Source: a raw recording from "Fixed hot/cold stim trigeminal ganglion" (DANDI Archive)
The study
Larval zebrafish are imaged by two-photon microscopy while flowing water is warmed and cooled in a fixed sequence, to study neuronal responses to heat and cold. The targets are the trigeminal ganglion, which holds the somatosensory neurons of the head, and the lateral hypothalamus.

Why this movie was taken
It is one of several planes from fish 49 (plane index 4, 5 days post fertilisation, nac -/-), each with its own run; it was not chosen for its content. Elavl3-H2B:GCaMP6s labels neuronal nuclei, brighter as calcium rises; the file name's 'vglut' may mean a second label. The plane is aimed at the trigeminal ganglion but may include neighbouring brain and ganglia. Single grey panel, 198 frames of 5.4 s (13 raw frames averaged), 0-1073 s; 0.434 µm per pixel, field about 167 µm. Smoothed, fixed contrast; no motion or bleaching correction. Sideways or depth shifts can mimic activity; brief events are blurred. Water: about 25 °C at start; 19 at 78 s; 25 at 106-139 s; 31 at 173 s; 29 at 195 s; 34 at 225 s; 32 until 320 s; cooling to 19 by 416 s; 18-19 until 509 s; 25 at 544-624 s; 32 at 665-731 s; 25.5 at 812 s; 18-19 at 924-977 s; 29 at 1009-1024 s; 26 at 1052 s; 32 at end.

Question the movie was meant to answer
Does fluorescence in any cells change with water temperature, and if so where and at which phases?

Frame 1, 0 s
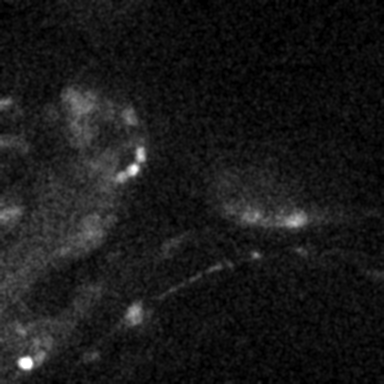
The system is the temperature sense of a larval zebrafish's head. Trigeminal neurons have bodies clustered in a ganglion between eye and ear, one branch in the skin and one entering the hindbrain. In other work, warming or cooling gates ion channels such as TRPs in subsets of these cells, and the resulting firing lets calcium in. Nuclear GCaMP6s reports that calcium slowly, so sustained changes should show better than single spikes. The experiment asks whether any cells follow the absolute temperature, its direction of change, or neither.

At about 25 °C, before the first cooling, this frame gives only a baseline. A string of compact, roughly 5 µm bodies, nucleus-sized, borders a rounded tissue lobe, and another very bright body lies among dimmer ones in a band of tissue beyond the lobe. Separate from both, a dim, tapering cluster holds two brighter nuclei. The bright bodies could be neurons with high resting calcium, strong reporter expression or autofluorescence; one frame cannot say. Which cluster is trigeminal is also uncertain, and the broad glow may be brain or out-of-focus tissue. A thin strand runs near a larger, isolated body; a histone-tethered sensor should not fill an axon, so it is probably a second label, or a skin or membrane edge. No temperature response can be read yet.

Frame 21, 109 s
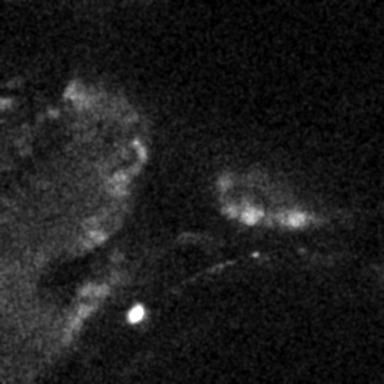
One brain neuron probably fires in a brief bout before the water has cooled appreciably. A nucleus inside the lobe, near its margin facing the band, is not visible to 16 s, bright at 22-27 s and gone by 33 s, while its neighbours hardly change. That speed and isolation fit a calcium transient; at about 24 °C it is more likely spontaneous than thermal.

No cell can yet be said to have answered the cooling to 19 °C or the rewarming, because the tissue itself moved in depth. By 109 s, with water back near 25 °C, the isolated body is far brighter, the string bordering the lobe has become a curved outline, a new band of tissue lies beside that body and the separate cluster shows a rim. Such unrelated structures changing together points to a different optical slice more than to shared calcium. The isolated body was also brighter from 16 to 71 s, then at 87-93 s fell back to near its starting level as the string regained its starting look, so its swings probably follow depth too, though a rewarming response is not excluded.

The small, very bright body is an exception: it fades steadily from the first frame and is lost in the background by about 98 s. Its calcium may have been falling from a high start, perhaps after laser onset, but bleaching or local movement would look similar.

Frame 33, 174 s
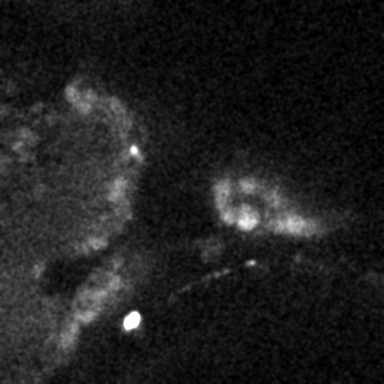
No neuron can yet be credited with sensing the rise from 25 to about 31 °C, because the tissue is still moving in depth. The isolated body, the cluster's rim and a small bright point on the lobe's border brightened together by 120-131 s, while the water held near 25 °C. They dimmed together at 142-153 s as warming began, with the lobe's curved outline returning, then recovered by 174 s. Most of what looks heat-evoked at 174 s had therefore already appeared without heat. Everything also shifted the same way by a few micrometres, which supports movement over shared calcium.

The better candidates are in the separate cluster, where bodies now close the ring around a dark centre and its tapering end has broadened, going beyond its look at 131 s. The compact, tapering form would suit a cranial ganglion with fibres in its core, possibly the trigeminal, but that is a guess. These bodies may be warm-activated neurons or may simply have entered the slice; repeating at later warmings in a matching slice would favour a response.

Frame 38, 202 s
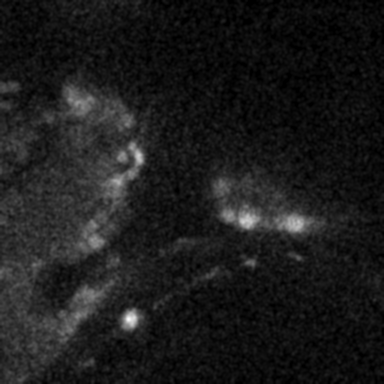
The cluster's neurons give no clean answer to the dip from 31 to about 29 °C or to the warming that follows, because the tissue has moved in depth again. The ring holds until about 185 s, then its upper bodies fade by 202 s. In the same seconds the isolated body dims, the bright point on the lobe's border gives way to a hooked outline, a faint round body beneath the cluster disappears and a new strand appears nearby. A calcium fall would not swap structures like this, so the ring I took for possible warm-activated cells at 174 s now looks more like a matter of slice.

Similar shifts came at about 90 s, soon after the water's coldest point, and at 142-153 s, after it had eased from 25.3 to 24.6 °C. All three follow a spell of cooling rather than the warming that has just begun, whereas the ring fills after warming. The tissue or its mount probably follows the water some 20 s late, so movement could imitate a delayed thermal response. Of the cluster's two main bodies, the one near the tapering end changes little, while the one on the lower rim dims by 202 s with the ring, making it a poorer reference.

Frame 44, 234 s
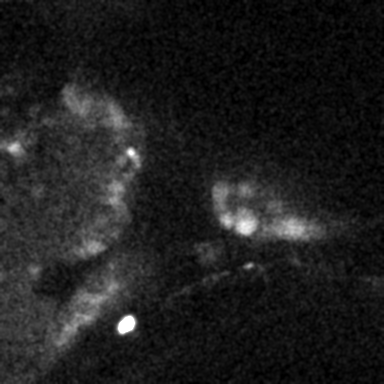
The neurons still give no separable response to heat, although the water reached its hottest so far, about 34 °C at 225 s. The tissue went on sliding away until about 212 s, well after warming resumed at 195 s, and came back by 234 s, lagging the water by some 20 s. The isolated body was weakest at 207 s, looked split at 212 s, then brightened into saturation by 223 s. The cluster's ring re-formed from 223 to 234 s, and the faint body beneath it and the bright point on the lobe's border returned as the upper strand vanished. This repeats the 142-174 s sequence, suggesting movement that trails each change of temperature.

The lower-rim body dimmed clearly around 212 s and recovered as the ring filled, so it follows the slice; the tapering-end body dipped less. Neither shows a clear calcium rise on heating, though a small one could be hidden.

One newcomer is worth following: a bright body inside the lobe, near the field's edge, faint at 218 s and strong from 223 s, before the ring closed. No such body was visible at 131-136 or 169 s in closely similar slices at 25-31 °C, which favours a heat-activated brain cell over one just entering the slice, though one event cannot settle it.

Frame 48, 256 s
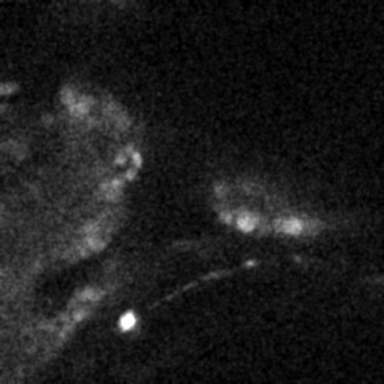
The heat-sensing neurons still show no separable response as the water eases from its 34 °C peak toward 32 °C, because the tissue slides out of the slice again. The point on the lobe's border fades between 245 and 251 s. By 256 s the hooked outline and the strand under the cluster are back, the cluster's upper bodies and the faint one beneath it have faded, and the isolated body has shrunk. The long, lower strand sharpens as cells dim, again pointing to depth rather than calcium.

The water has been cooling since 225 s, and the shift follows some 20 s later, as it followed the dip from 31 to 29 °C. A thermally lagging mount or tissue explains this better than slow random drift.

The heat candidate inside the lobe weakens by 245 s and is lost by 251 s, before most of the ring, which suits a brief response to the hottest water, above about 33 °C. Another body appears near the lobe's outer part, so slice change still contributes. The lower-rim and tapering-end nuclei persist with no clear heat response.

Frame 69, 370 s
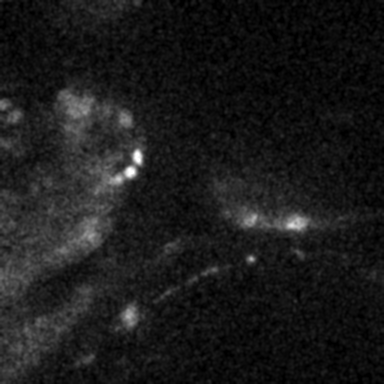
As the water cools from 32 °C through roughly 25 °C, the neurons lining the lobe give the best cold candidates so far, but the slice is moving too. During the 32 °C hold the tissue was fairly steady. The isolated body briefly gained a second lobe at 272 s, and the cluster's upper bodies faded slowly, so the heat evoked no clear sustained rise. The hooked outline was already resolving into a string by 316 s, before appreciable cooling. Its bodies then sharpened, and between 349 and 370 s two became strikingly bright.

This could be calcium rising in cold-activated cells. However, over the same seconds the isolated body dims sharply and separate round bodies emerge on the lobe's upper border and at the field's edge. The slice now resembles the one at the start, when a bright string was present without cooling, so a return to that depth is probably part of the cause.

The lower-rim body also shrinks and dims, making it a less dependable reference; lost warm activity is possible. The 18-19 °C hold should help separate these readings.

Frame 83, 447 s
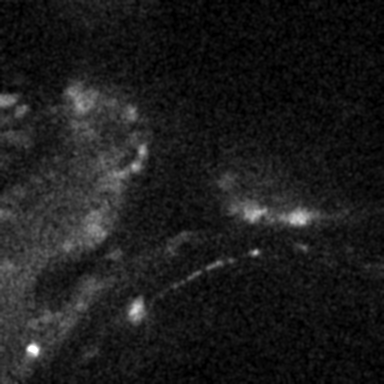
Two brain cells become good candidates for a response to cold. In the tissue band beside the isolated body, one is at most faint at 409 s, bright by 414 s as the water reaches 19 °C, then saturated and still bright to 447 s. Near the field's edge, another brightens at 376-387 s as the water falls through 25-23 °C, dips at 398 s, stays bright from 403 to 436 s and drops by 447 s, still in the cold. Neighbouring cells, the cluster and the strand hardly change over either onset, so sharp calcium rises fit better than a whole-slice shift. Small local movement remains possible, and one cooling cannot tie the cells to temperature.

The lobe's string behaves differently. Its two bright bodies fade from about 376 s, the upper one ahead, while cooling is still under way; the lower one goes between 403 and 425 s. The rest of the tissue keeps nearly the same slice until about 435 s, so falling calcium is favoured here over loss of focus, although the tissue drifts sideways by about 2 µm. The string therefore does not signal sustained cold; adapting cells driven by falling temperature are possible. By 447 s the cluster's upper part is reappearing, so depth is changing again. The cluster's two main bodies remain bright in the cold, weakening the lost warm activity I suggested at 370 s.

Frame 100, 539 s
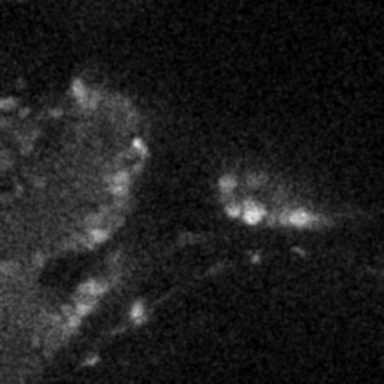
The cold candidate in the tissue band does not signal sustained cold. It dims by 463 s, partly recovers at 479 s, fades again by 490 s and is gone by 507 s, all while the water stays at 18-19 °C. This corrects my 447 s reading of a rise that lasts in the cold. Because the lobe, cluster, strand and isolated body stay fairly steady meanwhile, the cell may be firing in bouts and then adapting, or be spontaneously active; small local movement remains possible. The cluster's two main nuclei hold steady through the cold.

Rewarming brings no separable response. Little changes by 523 s, but by 539 s, near 25 °C, the cluster's upper bodies reappear, nuclei in the band and on the lobe's border brighten, and the strand breaks up. Such a joint change again suggests a depth shift during warming. The isolated body dims this time, instead of brightening with the ring as at 234 s, so the slice probably is not the same. Warm activity in the ring or band remains unproven.

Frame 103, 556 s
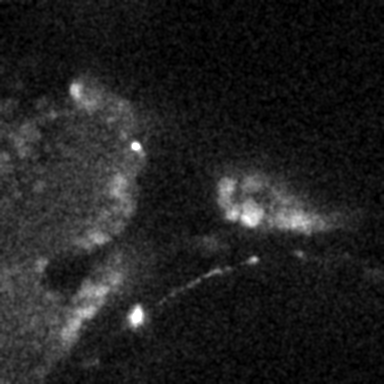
The neurons still show no separable warm response as the water settles at 25 °C, because the tissue keeps moving through the slice. The isolated body brightens step by step to saturation by 556 s, while the point on the lobe's border sharpens, the cluster's ring fills in and its tapering end broadens. Over the same seconds, the bodies at the field's edge and beyond the isolated body fade. The single nucleus at the tapering end blurs into a broader group, as if neighbouring nuclei were entering the slice.

The strand re-forms over some 45 µm within about 15 s, far too fast for axon growth, so an existing process or membrane edge has probably come into focus. It points toward the isolated body, but a gap leaves any connection a guess.

The ring, isolated body and border point now brighten together much as at 234 s, so the mismatch I noted at 539 s was only a stage in the shift. With similar looks at 25 and 34 °C, this pattern is a poor heat signal.

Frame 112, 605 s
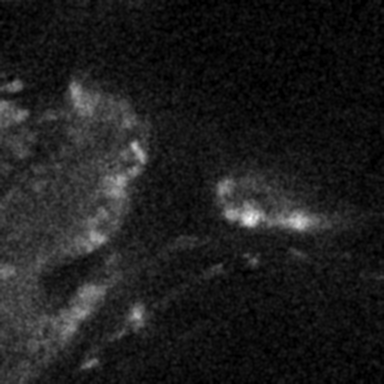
The ganglion and brain cells show no separable calcium change while the water holds near 25 °C. The slice is stable until about 572 s, then drifts back through the tissue. The isolated body falls from saturation to a dim remnant, and the strand breaks into faint fragments. By 599-605 s the point on the lobe's border has opened into the hooked outline, while the cluster's upper bodies thin out and small elongated bodies sharpen at the field's edge and beyond the isolated body. Some structures fade as others appear, which suits a change of depth better than a shared drop in calcium.

The tapering end narrows from a broad group to one distinct nucleus, supporting my guess that neighbouring nuclei had entered the slice. It and the lower-rim nucleus stay bright throughout.

With temperature constant, this works as a control: changes this large need no thermal stimulus, though delayed settling of the mount after rewarming is possible. The coming warming will start from this shifted slice.

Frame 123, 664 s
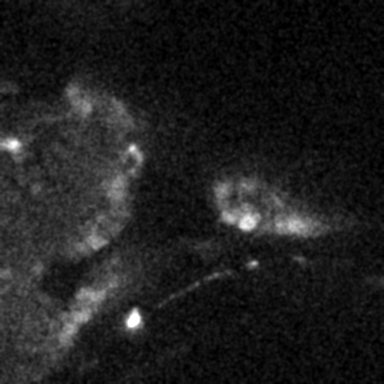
The brain holds the best heat candidate yet, but the ganglion neurons give no separable warm response. A body inside the lobe, near the field's edge, is absent at 654 s, bright at 659 s and brilliant at 664 s, as the water reaches 32 °C. It lies within about 2 µm of the heat candidate of 223-245 s once sideways drift is allowed for, so it is probably the same cell. At 583 s, in a similar slice at 25 °C, the spot was dim, which favours calcium over depth. The cell is therefore lit in both hot phases, though it was silent through most of the first 32 °C hold.

Through most of the warming, to 654 s, the lower-rim and tapering-end nuclei show no rise. Then, within about 10 s, the isolated body saturates, the strand re-forms, the cluster's ring fills and its tapering end broadens. The bodies at the field's edge and beyond the isolated body vanish over the same seconds. This repeats the 556 s pattern seen without heat, so an abrupt depth shift probably explains it; the isolated body is smeared at 659 s, perhaps by a brief movement of the fish. If the lobe cell dims during the 32 °C hold while its neighbours stay put, calcium becomes likelier.

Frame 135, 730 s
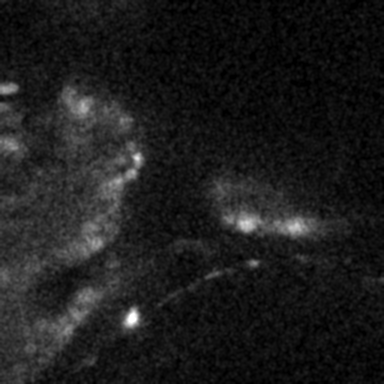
The brain cell inside the lobe fires on and off through the 32 °C hold instead of signalling heat steadily. It falls from brilliant at 664 s to a weaker level at 675 s, recovers partly at 681 and 692 s, is dim from 697 to 714 s, brightens sharply at 719-724 s and is partly faded by 730 s. Its first fall is ambiguous, because the isolated body enlarges and a faint body appears beneath the cluster over the same seconds. The rise at 719 s is stronger evidence for calcium, since most neighbours change little between 708 and 719 s. Similar slices at 24 °C (534 s) showed nothing here, so warmth may permit the bouts; but the cell was also silent at 256-267 s in a similar slice at 32 °C, so heat alone does not set its level.

The ganglion-like cluster still gives no separable response. Its ring is full to 686 s, then the upper bodies thin out by 730 s. The isolated body shrinks, the border point opens into a loop and then a hook, and elongated bodies emerge at the field's edge. This suits slow depth drift better than adaptation to heat. The lower-rim and tapering-end nuclei persist without a clear change.

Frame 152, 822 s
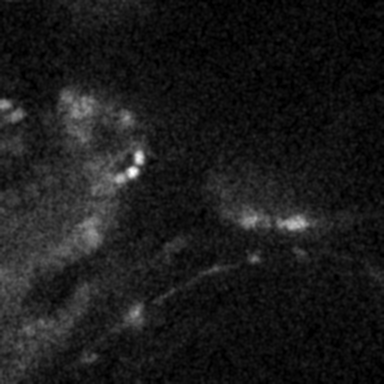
As the water starts to cool, the heat candidate inside the lobe falls silent: it is bright at 735-741 s, near 32 °C, weaker at 746 s and gone by 752 s, while the isolated body, strand and cluster hardly change. This again favours warm-permitted calcium over a change of slice.

Neurons lining the lobe brighten again as the water cools from 32 °C through about 25 °C, the second cooling in which they do so, though the slice changes with them. The border's hook is still open at 763 s. It then resolves into a string of round nuclei, two of them very bright by 790-806 s. The same sequence came at 349-370 s. The string was not bright at 25 °C after rewarming (544-605 s), so a real response would follow falling temperature, not 25 °C itself.

The rival reading for this brightening is that cooling returns the tissue to the same depth. Between 763 and 773 s the isolated body drops from saturation, then keeps dimming; the cluster's upper rim and lower-rim nucleus fade, and the faint arch beneath the cluster becomes a short oblique streak. The tapering-end nucleus stays bright and sharpens. If the string dims while this slice holds as cooling continues, adapting cells become likelier.

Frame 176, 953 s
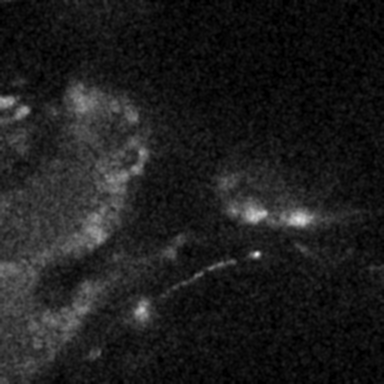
Two neighbouring brain nuclei near the field's edge give the clearest activity of this cooling. The inner one brightens at 833-839 s near 25 °C, fades by 866 s and is bright again at 882-904 s as the water falls from 23 to 21 °C. It then dims as the outer one flares at 910-926 s, around 20-19 °C, and partly recovers at 942-959 s. Opposite changes in cells a few micrometres apart suit separate calcium rises, not depth. The inner nucleus was also bright at 381-441 s, so it is active in both long coolings, but in bouts; it gave no clear response in the short cooling to 19 °C at 78 s.

Neurons lining the lobe do not keep signalling as the water cools to 18-19 °C, as in the first long cooling. Of the string's two brightest nuclei, the lower dims by 844 s and the upper by 888 s. The slice shifts between about 828 and 850 s, so this fade is weaker evidence for adaptation than that of 376-430 s, and the upper faded first last time. By 953 s the string opens toward a curved outline, the cluster's upper body returns and the strand sharpens.

A small nucleus deep in the lobe shows only at 866-893 s, perhaps a brief response to cooling. No bright cell reappears in the tissue band as 19 °C is reached, so the cold candidate of 414 s is not confirmed.

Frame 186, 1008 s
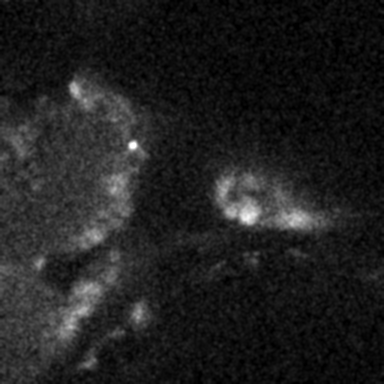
The neurons show no separable response to rewarming from about 19 to 29 °C, because the slice shifts again. Through the cold hold to 980 s the tissue barely changes, and the cluster's two main nuclei stay bright, so they signal no obvious adaptation to cold. As warming proceeds, the strand breaks up by 991-997 s and the isolated body dims. The field-edge cells then fade and are gone by 1008 s. Losing cold-driven calcium could explain those cells alone, but not the strand's simultaneous loss, and similar bodies were present at 32 °C.

The fastest change comes between 997 and 1008 s: the cluster's ring fills, its tapering end broadens, nuclei in the tissue band sharpen and the point on the lobe's border saturates. This could include warm-activated calcium, but the ring and point looked similar at 25 °C. Strand loss and ring filling with a dim isolated body also match 539 s, so rewarming from cold probably moves the tissue along a repeatable path. If so, the isolated body should brighten next.

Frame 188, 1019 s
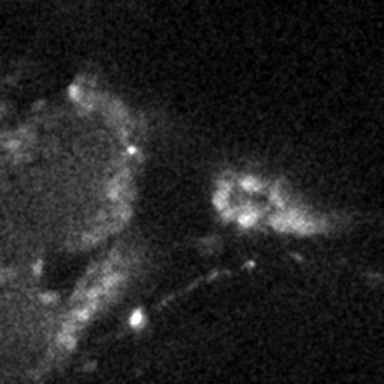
The cluster's neurons still give no separable warm response at 29 °C, because the tissue keeps moving along the path seen after the first rewarming. The isolated body climbs from dim to saturated between 1008 and 1019 s, as predicted, while the ring fills, its upper nucleus brightens and the tapering end broadens from one main nucleus to a group. The isolated body, border point and cluster's lower rim all shift the same way by 2-3 µm, and the elongated bodies beyond the isolated body fade, so new depth explains more than shared calcium. The ring's upper nucleus is brighter than at any earlier time and could be warm-activated, but the slice has also gone further along its path than at 556 or 675 s, so no earlier frame is a fair comparison.

The strand re-forms over about 45 µm, mostly within the last 5 s, further evidence that an existing structure enters focus.

No brilliant cell appears inside the lobe, although the tissue passed through a slice like that of 664 s at about 1008 s. This favours calcium over depth for that earlier flash, and fits a cell that needs water warmer than about 31 °C; the final warming to 32 °C can test it again.

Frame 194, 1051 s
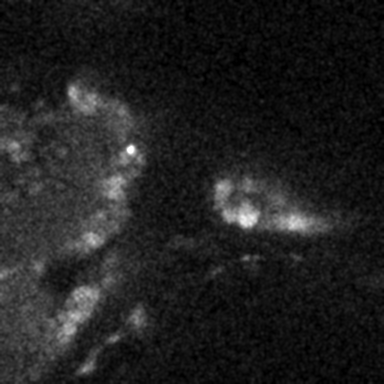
The cluster's neurons may hold one weak warm candidate as the water cools from 29 to about 26 °C, but tissue movement again explains most of the change. The ring's upper nucleus is brightest at 1019-1029 s and already weaker by 1035-1040 s, while the isolated body stays bright and the strand remains. Calcium falling in a warm-activated cell could do this. However, the band beside the isolated body is already narrowing, and upper-ring bodies faded similarly at a steady 32 °C (686-730 s) and near 25 °C (572-605 s), so slow drift is more likely.

The abrupt step comes between 1040 and 1046 s: the isolated body drops from saturation, the strand breaks up, and an oblique, elongated process or row of cells appears beyond that body. The tapering end narrows to one main nucleus as the lower-rim nucleus brightens. Loss and gain together fit a new depth, much as at 599-605 s, and not a shared calcium fall. The border point stays bright, so the hooked stage has not been reached.

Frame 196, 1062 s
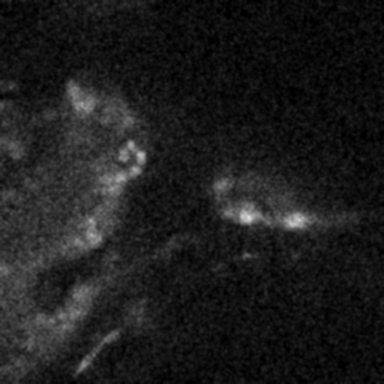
The neurons again give no separable warm response as the water starts its last rise from about 26 °C, because the tissue slides on through the slice. The saturated point on the lobe's border weakens by 1057 s and by 1062 s has given way to several small bodies around a dark centre, so the hooked stage missing at 1051 s has now arrived. Over the same seconds the isolated body nearly vanishes, the cluster's upper bodies fade and the band beside the isolated body blurs. Fading cells alongside newly resolved ones fit depth better than falling calcium. This resembles 142-153 and 202 s, and like them it trails a spell of cooling, here from 29 to 26 °C, instead of marking the new warming.

The tapering-end nucleus sharpens and stays bright, while the lower-rim nucleus dims somewhat, so neither shows heat activation.

The oblique structure beyond the isolated body becomes thin, straight and continuous over about 25 µm, which makes a process or membrane edge likelier than the row of cells I offered at 1051 s.

No brilliant cell appears inside the lobe, but this slice no longer matches 664 s and the water is only about 27 °C, so this does not test the heat candidate.

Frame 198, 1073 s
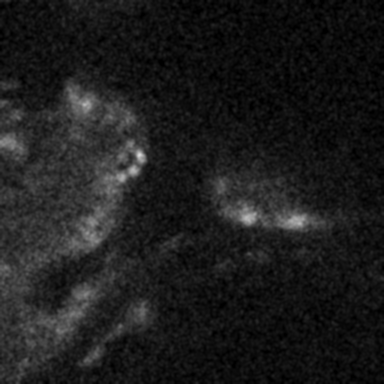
The brain's heat candidate may be starting to answer a third hot phase as the water warms from about 27.5 to 32 °C. A body inside the lobe, at the field's edge, brightens between 1068 and 1073 s, within about 3 µm of the cell lit at 664-741 s. It is far weaker than the 664 s flash, one frame cannot settle it, and the slice differs, so it may not be the same cell.

The other neurons end the run without a proven temperature response. On the lobe's border, three outer nuclei sharpen into a beaded arc while those on the inner and upper side dim by 1068 s. Warm-activated calcium in the outer cells is possible, but similar rearrangements came with slice shifts. The isolated body partly returns as the oblique structure beside it becomes broken and patchy, and the strand fragment under the cluster blurs, so depth is probably still changing. That patchiness reopens the choice between a process and a row of cells.

The cluster's lower-rim and tapering-end nuclei dim slightly, giving no heat activation.

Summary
Trigeminal somatosensory neurons lie in a ganglion between eye and ear and link the skin to the hindbrain. In other work, heat or cold opens TRP channels in subsets of them; here nuclear GCaMP6s would report the resulting calcium slowly. The tapering, ring-like cluster is probably this ganglion: in neighbouring planes of the same fish it is a packed mass of nuclei outside the brain. Its two main nuclei persist through cold and warmth (256, 605, 953, 1073 s) with no clear thermal response, and its upper ring fills and thins at 25 °C as well as 32 °C.

The tissue repeatedly moved through the slice, some 20 s behind the water: after warming the isolated body saturated and the ring filled (120-131, 174, 234, 556, 664, 1019 s), and after cooling or a steady minute they faded. Against this, single brain cells changed alone. One inside the lobe was lit at 223-245 s and on and off at 659-741 s; two at the field's edge were active in the long coolings; one in the band flared at 414 s and was gone by 507 s; another flashed only at 22-27 s. Nuclei lining the lobe brightened during both long coolings (349-370, 773-806 s), then faded before or during the cold holds.

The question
Yes for a few brain cells, at the level of candidates; no for the ganglion in this plane. The best is the cell inside the lobe, clearly bright only when the water was above about 31 °C (223-245, 659-741 s, perhaps 1073 s) and dim in similar slices at 25-31 °C. In a separate run one plane away, a cell at the same spot also brightened mainly in the hot phases (218, 294-300, 659-741 s). It fires in bouts and was silent through most of the first 32 °C hold. For cooling, the inner edge nucleus (376-441, 833-839, 877-904 s) and the lobe's border string repeat in both long coolings. The string's fade at 376-430 s came with little change of slice, but its brightening came with one, and it was also bright at 0 s before cooling.

The ganglion's upper nucleus follows depth so closely that any warm response here is small; changes at constant temperature (572-605 s) act as an internal control. Two planes away, a nucleus at nearly the same place is brighter at 30-34 °C than at 25 °C in similar slices, so warm-activated ganglion cells may exist just outside this slice. The band cell did not recur in the second long cooling.

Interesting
1. The lobe cell may be a central neuron whose bouts are permitted by heat, or by a state that heat brings on. Confidence is moderate that it is calcium and low to moderate that temperature drives it; volumetric imaging with a calcium-independent nuclear label, with repeated and omitted hot phases, would test this.

2. The strand is sharp whether the isolated body is dim (0, 953 s) or saturated (256 s), so their signals partly separate. Branched, thin processes lie beneath the ganglion in neighbouring planes, so a process carrying the second label is likelier than a membrane edge. I am fairly sure the strand is not growing but unsure what it is; a depth stack with separate colour channels and a nerve marker would tell.

3. The very bright body in the band at 0 s faded over about 98 s and did not return; the cell that flared at 414 s lies about 5 µm away, so it is probably a neighbour. The first could be responding to laser onset, though bleaching or movement is as likely. Repeated laser starts after dark rests, at constant temperature, would distinguish recovery from bleaching.

